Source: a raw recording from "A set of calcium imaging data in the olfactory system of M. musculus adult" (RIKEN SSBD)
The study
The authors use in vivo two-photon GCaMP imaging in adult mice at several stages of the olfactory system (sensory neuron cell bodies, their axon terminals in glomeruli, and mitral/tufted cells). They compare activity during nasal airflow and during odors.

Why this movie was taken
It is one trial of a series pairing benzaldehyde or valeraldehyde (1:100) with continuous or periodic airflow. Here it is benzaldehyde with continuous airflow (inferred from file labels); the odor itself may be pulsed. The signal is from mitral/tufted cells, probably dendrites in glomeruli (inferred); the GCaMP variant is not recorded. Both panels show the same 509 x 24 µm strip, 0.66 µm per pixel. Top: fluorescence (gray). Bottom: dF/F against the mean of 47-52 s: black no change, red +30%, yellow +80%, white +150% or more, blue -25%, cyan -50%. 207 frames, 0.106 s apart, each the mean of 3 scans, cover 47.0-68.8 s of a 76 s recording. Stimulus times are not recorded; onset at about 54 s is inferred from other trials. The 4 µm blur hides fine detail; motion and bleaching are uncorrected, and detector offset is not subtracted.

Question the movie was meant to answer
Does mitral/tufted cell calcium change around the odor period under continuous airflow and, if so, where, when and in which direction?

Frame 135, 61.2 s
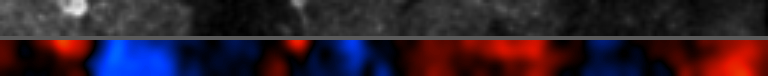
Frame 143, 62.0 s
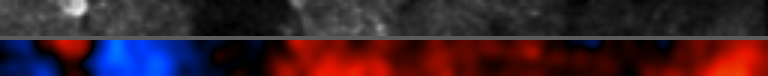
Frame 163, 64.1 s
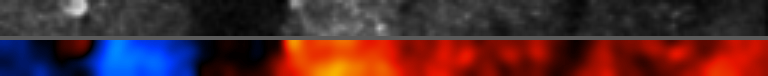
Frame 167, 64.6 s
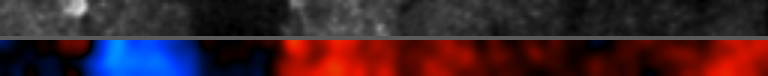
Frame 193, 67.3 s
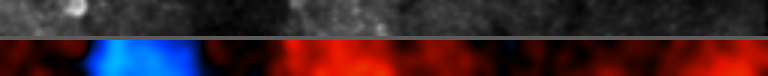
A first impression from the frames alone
A slow second phase of activity builds after the odor response has ended. Seen: this unit falls to about -5% near 61.0-61.2 s, then climbs in steps to about +45% by 64.1 s and bursts between about +25% and +45% until 68.8 s. Its pre-odor bursts were only about 10-15%. The climb takes about two seconds, against about 0.2 s for odor onset, and lacks the 0.6 s beat. Notes report it in the companion trial but not in the periodic-airflow benzaldehyde trial or the valeraldehyde trials. Inference: lingering odor, post-inhibitory release, persistent excitability or renewed airflow drive. A silent interval before the climb is not what simple slow clearance of the odor response predicts.

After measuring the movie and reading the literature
Smell-responsive patch brightens again after the smell stops
In both (2 of 2) steady-airflow benzaldehyde trials examined, one patch of mouse olfactory-bulb output-cell dendrites fell to about its resting level within a second of the last odor pulse and then climbed over two to three seconds to a higher level that lasted to the end of the movie, whereas in 3 of 3 valeraldehyde trials the same patch went dark; the cause is untested.

The cause of this signal cannot be tested here: there is no odor-sensor trace, sensory-axon imaging, breathing trace or blocked inhibition. What can be tested is whether the second phase is real and specific.

It is real. One patch of mitral/tufted dendrites, presumably a glomerulus, was strongly driven by ten benzaldehyde pulses in continuous airflow. After the last pulse (peak 60.2 s) it fell to its resting level by about 61 s, then rose to a decoded dF/F of about 0.36, its lowest late value (0.24) above its highest pre-odor value (0.15). The gray panel gives +53 to +73% depending on the baseline window. The rise fills the patch, stops at its borders and survives subtraction of neighbors; registration shifts are at most 0.2 pixel. Averaging and blur could not create it.

Three descriptions need narrowing. The late signal does not burst: fluctuations are no larger than before odor. The dip is a return to baseline, not a demonstrated undershoot. The missing 0.6 s beat is expected, since it is absent before odor too.

It occurs in 2 of 2 continuous benzaldehyde trials. In 3 of 3 valeraldehyde trials the same patch, also excited, drops to roughly half its baseline for seconds. A valve or airflow event shared by all trials is therefore unlikely. In the single periodic benzaldehyde trial the patch climbs from a deep trough only to its own baseline. Late gray levels look alike in all three benzaldehyde trials, but contrast was probably set per movie, so I do not rely on that.

My preferred reading, at 0.4, is sensory input that outlasts the pulses and is briefly masked by after-suppression. A neighboring patch in the periodic trial gives enlarged sniff-locked pulses for about 3 s after odor, not seen with valeraldehyde, and the far-right patch stays high. But several measurements go against it: those pulses vanish when the continuous-airflow signal is highest, the neighbor decays while this patch rises, and this patch's own sniff-locked signal is reduced after benzaldehyde. A circuit after-state such as loss of inhibition stands at 0.35; the opposing slow trend in a suppressed patch (r -0.55, -0.72) disappears when detrended (0.03, -0.20).

The source paper was not readable. The nearest paper opened, PMC13066794, reports odor-specific post-odor activity in the same kind of dendrites, mostly inverted. What is left is an excited-baseline-excited course with odor-dependent sign, in one unit and two trials: a new case of a known kind.

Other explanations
1. Release from or reshaping of lateral inhibition, or other circuit after-state (about 0.35). For: within 62-69 s the unit rises as columns 32-58 sink (r -0.55, -0.72). Against: detrended r only 0.03 and -0.20, so this is shared slow trend, not coupling; 32-58 was suppressed already during odor. Not testable further here.
2. Benzaldehyde undoes adaptation to continuous airflow (about 0.1). For: late gray level (0.24-0.265) resembles the unit's level in periodic 66 (0.26 before; 0.24-0.26 late) versus 0.145 before odor in 64/65. Against: every movie has about 0.2% black and 0.1% white pixels, so contrast was probably set per movie, and the 66 field is shifted; absolute levels cannot be compared safely. Valeraldehyde does the opposite under the same airflow.
3. Spontaneous breathing or arousal change (about 0.06): breathing not recorded; the same course occurs in 2 of 2 trials and not after valeraldehyde.
4. Second valve event or renewed periodic airflow (about 0.03): no 1.67 Hz beat after odor; not in valeraldehyde. A benzaldehyde-line leak or odor left in tubing is not excluded and belongs under lingering input.
5. Imaging artefact (about 0.03): see artefact checks.
Remainder: unknown.

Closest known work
PMC13066794 (opened; iScience 2026): nearest. Two-photon Thy1-GCaMP6f imaging of M/T dendrites by glomerulus; odor-specific activity persists seconds after odor end; release of inhibition proposed. Differs: 5 s odors, inverted (anticorrelated) OFF responses overall. Left as new: only that one ON-excited unit returns to baseline and is then excited again, with odor-dependent sign, under continuous airflow with pulsed odor; single units of this type may be in that paper's heatmaps, which I could not see.
PMC3761593 (Patterson et al. 2013, odor afterimage): tried, not available; known from title.
Matsumoto et al. 2009 (persistent mitral discharge): reference only, in PMC8059884.
PMC8059884 (passages opened): glutamate onto M/T dendrites may return slowly after offset or rise slowly; no dip-then-climb in passages read.
PMC3610170 (passages opened): apparent offset responses can follow sniff bursts.
PMC6397952 (passages opened): cells signaling concentration decrements on single sniffs.
PMC5719977 (passages opened): odor history; nothing on this pattern in passages read.

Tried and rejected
Motion, saturation, duplicate frames, neighbor bleed, color decoding. Baseline window choice: 47-50, 50-53, 52-54.2 s all keep the rise. Averaging three scans (0.1 s) and 4 µm blur cannot make a sustained multi-second rise, and the gray panel shows it; the excerpt ends at 68.8 s, so its end is unseen. dF/F normalization may shape the contrast with periodic airflow and the percentage, not the rise itself.
Bursting/stepping; true undershoot in 64/65; 1.67 Hz re-drive. Frame-level coupling to the suppressed unit: none in 64/65 (0.03, -0.20); -0.61 in 66, where both units are sniff-modulated.
My earlier windows for post-odor sniff-locking were not aligned to the last odor pulse; aligned in a check, which shortens the outlasting pulses from about 4 s to about 3 s. The '50% of last peak' measure failed for this unit.

